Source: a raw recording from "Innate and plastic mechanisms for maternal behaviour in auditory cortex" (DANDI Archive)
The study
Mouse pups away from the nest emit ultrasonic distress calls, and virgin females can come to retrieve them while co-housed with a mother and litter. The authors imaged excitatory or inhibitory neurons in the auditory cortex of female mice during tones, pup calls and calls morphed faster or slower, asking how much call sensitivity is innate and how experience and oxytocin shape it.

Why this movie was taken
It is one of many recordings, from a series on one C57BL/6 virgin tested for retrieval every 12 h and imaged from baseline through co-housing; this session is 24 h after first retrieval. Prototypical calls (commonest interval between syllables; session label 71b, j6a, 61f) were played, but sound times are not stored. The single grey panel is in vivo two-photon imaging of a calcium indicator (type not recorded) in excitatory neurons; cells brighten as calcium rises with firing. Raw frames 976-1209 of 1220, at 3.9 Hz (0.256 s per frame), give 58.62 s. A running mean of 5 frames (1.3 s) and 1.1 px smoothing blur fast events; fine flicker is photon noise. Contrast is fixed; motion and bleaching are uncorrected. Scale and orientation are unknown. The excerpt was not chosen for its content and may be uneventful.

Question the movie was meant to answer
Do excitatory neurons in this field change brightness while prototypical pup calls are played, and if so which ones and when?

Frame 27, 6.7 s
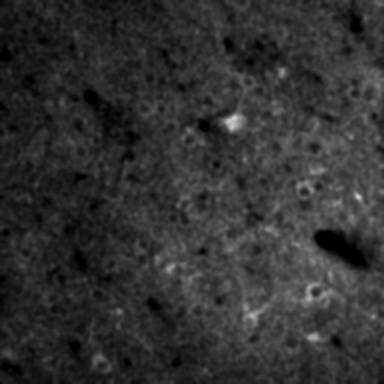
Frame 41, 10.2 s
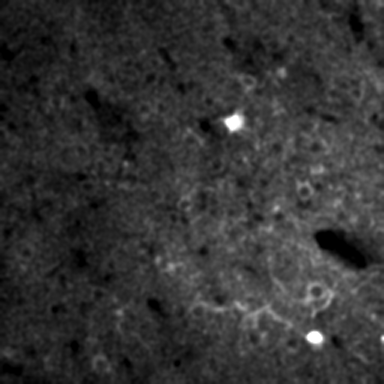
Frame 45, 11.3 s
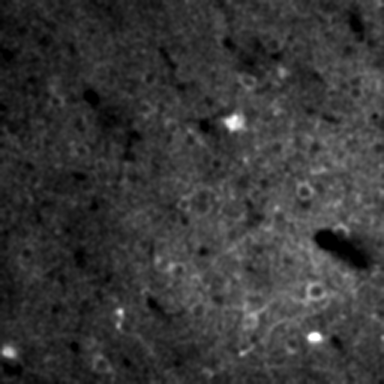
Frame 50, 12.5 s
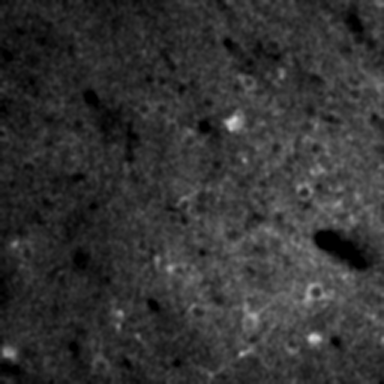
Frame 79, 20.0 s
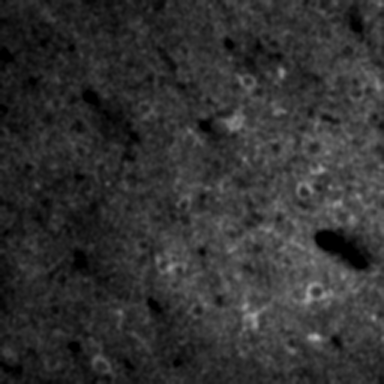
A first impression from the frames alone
The forked dendrite's first four events are almost evenly spaced, then the rhythm breaks. Seen in frames: the fork is bright near 3.8, 16.9, 29.7 and 42.2 s, giving intervals of about 13.1, 12.8 and 12.5 s, then again near 49.7 s, after only about 7.5 s. The summary found no reliable fixed period across all events, but this one neurite keeps near-regular time for four events, close to 50 raw frames each. Inference: it could follow a repeated sound or trial structure, a slow network rhythm, or chance. The fifth event is off the rhythm, and near 55 s, when another would be due, the fork is not clearly seen; only a weak, diffuse rise of other fine processes occurs. The pattern was found after looking, in one element with five events.

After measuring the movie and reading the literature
Dendrite's four even flashes: no proven clock
In a mouse hearing pup calls, one nerve-cell branch flashed five times; the first four flashes were almost exactly 13 seconds apart, but the fifth came early and none came when next due, so a real rhythm is not shown, and one minute of film cannot rule it out.

Three tests that would settle this could not be run: sound times are not stored, 975 earlier raw frames are unavailable, and the source paper with its trial interval could not be opened. The cause of the spacing is therefore untested.

What is seen is one forked neurite with five events. It brightens by 36-74%, at least 6.5 robust SD in the stem. Three of its four intervals are near-equal, 12.97, 12.82 and 12.48 s; the fourth is 7.59 s. No sixth event appears when one would be due near 55 s. The event list is stable between 4 and 6 SD, though at 3 SD an extra bump would break the run. Drift is under a pixel. The 5-frame average widens events but cannot create a spacing of 50 frames. The excerpt, a fifth of the recording, could have happened to catch a short run.

Taken alone, such a run occurs in about 0.1% of random five-event trains, and in about 1% of surrogate sets when 21 multi-event elements in six movies are allowed for. That still does not cover the other patterns a viewer might have picked. In the 48 h recording an element that seemed to tick every 69 frames lost its regularity when a missed event was included.

Four of the five onsets fall among onsets of other elements; the 29 s event has none. Since several elements may be pieces of one cell, I merged correlated ones. The association held, with p from 0.013 to 0.039, but each single coincidence was modest. The fork also leads two bright spots by about three frames. Joining collective activity does not by itself mean chance timing, because that activity could be driven by sound.

Do the other elements share a 12.8 s beat? Four of five predicted windows contain some onsets, yet the fork's phase ranks only 6th to 15th of 50 and no phase is significant. This negative is weak: the same fold found an injected beat only 23-65% of the time. Nominal hints at 25 and 30 frames, a 50-frame peak in another mouse and a non-significant 40-frame peak across movies do not agree on one period. None of five other movies held a robust regular element, but the fork itself was not recognised in any, so this is no test of the same neurite.

Inferred: most likely a chance run in a cell that joins irregular clustered activity (about 60%), with a repeated sound (25%) or a slow rhythm (10%) still open. The nearest known result is slow periodic dendritic calcium in the accessory olfactory bulb; coactive cortical ensembles are ordinary. What remains new is one unproven four-event run.

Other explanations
(1) A sound repeated every 12.8 s, answered selectively by the fork (about 25%). For: 49-51-frame intervals; after merging, four of five predicted windows hold onsets of other elements (9, 8, 0, 3, 4 with 75 clusters; 4, 3, 0, 1, 2 with 20). Against: the 28.9 s window holds none; the fork's phase ranks only 6th-15th of 50 and the best phase is not significant (p 0.25-0.65; p=0.48 unmerged); the fifth event is off the beat and the sixth is absent. Limit: with an injected beat of 1-6 onsets the fold put the right phase in the top two only 23-65% of the time, so it cannot exclude a beat. In same-mouse rec_15980857 the same phase gives 0, 0, 3, 14, 0, but a different call set was played and trial start may differ. Power at 50 frames is near chance in five movies and high (9.6) in rec_15980518, another mouse, which is a measurement in favour of some 50-frame structure there. Pooled over six movies the best session factor is 40 frames, not significant (p=0.06; 0.22 corrected), and the fork is not locked to it. (2) Intrinsic or network rhythm near 0.08 Hz (about 10%): for, the nearly solitary 29 s event; against, early fifth, missing sixth. (3) A 10-frame grid (about 4%): intervals near 5, 5, 5, 3 units; the population gives no 10-frame peak (p=0.78). (4) Motion, focus, averaging or display artefact (<1%): checks.

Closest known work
Nearest: PMC7244196 (opened), infra-slow periodic calcium events in mitral-cell apical dendrites of the accessory olfactory bulb, awake mice. Same: slow near-regular dendritic calcium events. Different: other region and cell type, many cells over minutes, periodicity tested. What would be new here, if real, is one auditory-cortex neurite with a four-event run during pup calls; that is not established. PMC8376248 (opened): coactive pyramidal ensembles in visual cortex, spontaneous and evoked; same, recurring coactivity; different, somata and no regular timing. PMC2214813 (opened): sparse sound responses in unanesthetised rat auditory cortex; different, electrophysiology with known sounds. PMC3689151 (opened): hippocampal sequences tested against event-swapping surrogates; method only. PMC13321355 (opened) and PMC8387235 (opened): maternal-plasticity papers; the passages read do not give this study's trial timing.

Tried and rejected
Drift or focus. Folds of other elements at 50, 49.9, 25, 30 and 10 frames: only 25 gave a nominal p=0.022 and 30 gave 0.056, uncorrected for five periods. Frame-shuffled vector strength peaks at 25 and 30 frames exceed their null, but that null ignores clustering in time. A 25-frame beat would contain the fork's 50-frame gaps, so this is a weak hint against my reading; it leaves the fifth event about 4 frames off. Pooled six-movie fold: 40 frames, not significant. Regular element in rec_15980871: dissolved. Fork in rec_15980857: not recognised. Same-cell double counting: the population link survives merging (p 0.013-0.039), the 50-frame fold stays non-significant, and its power control was poor.

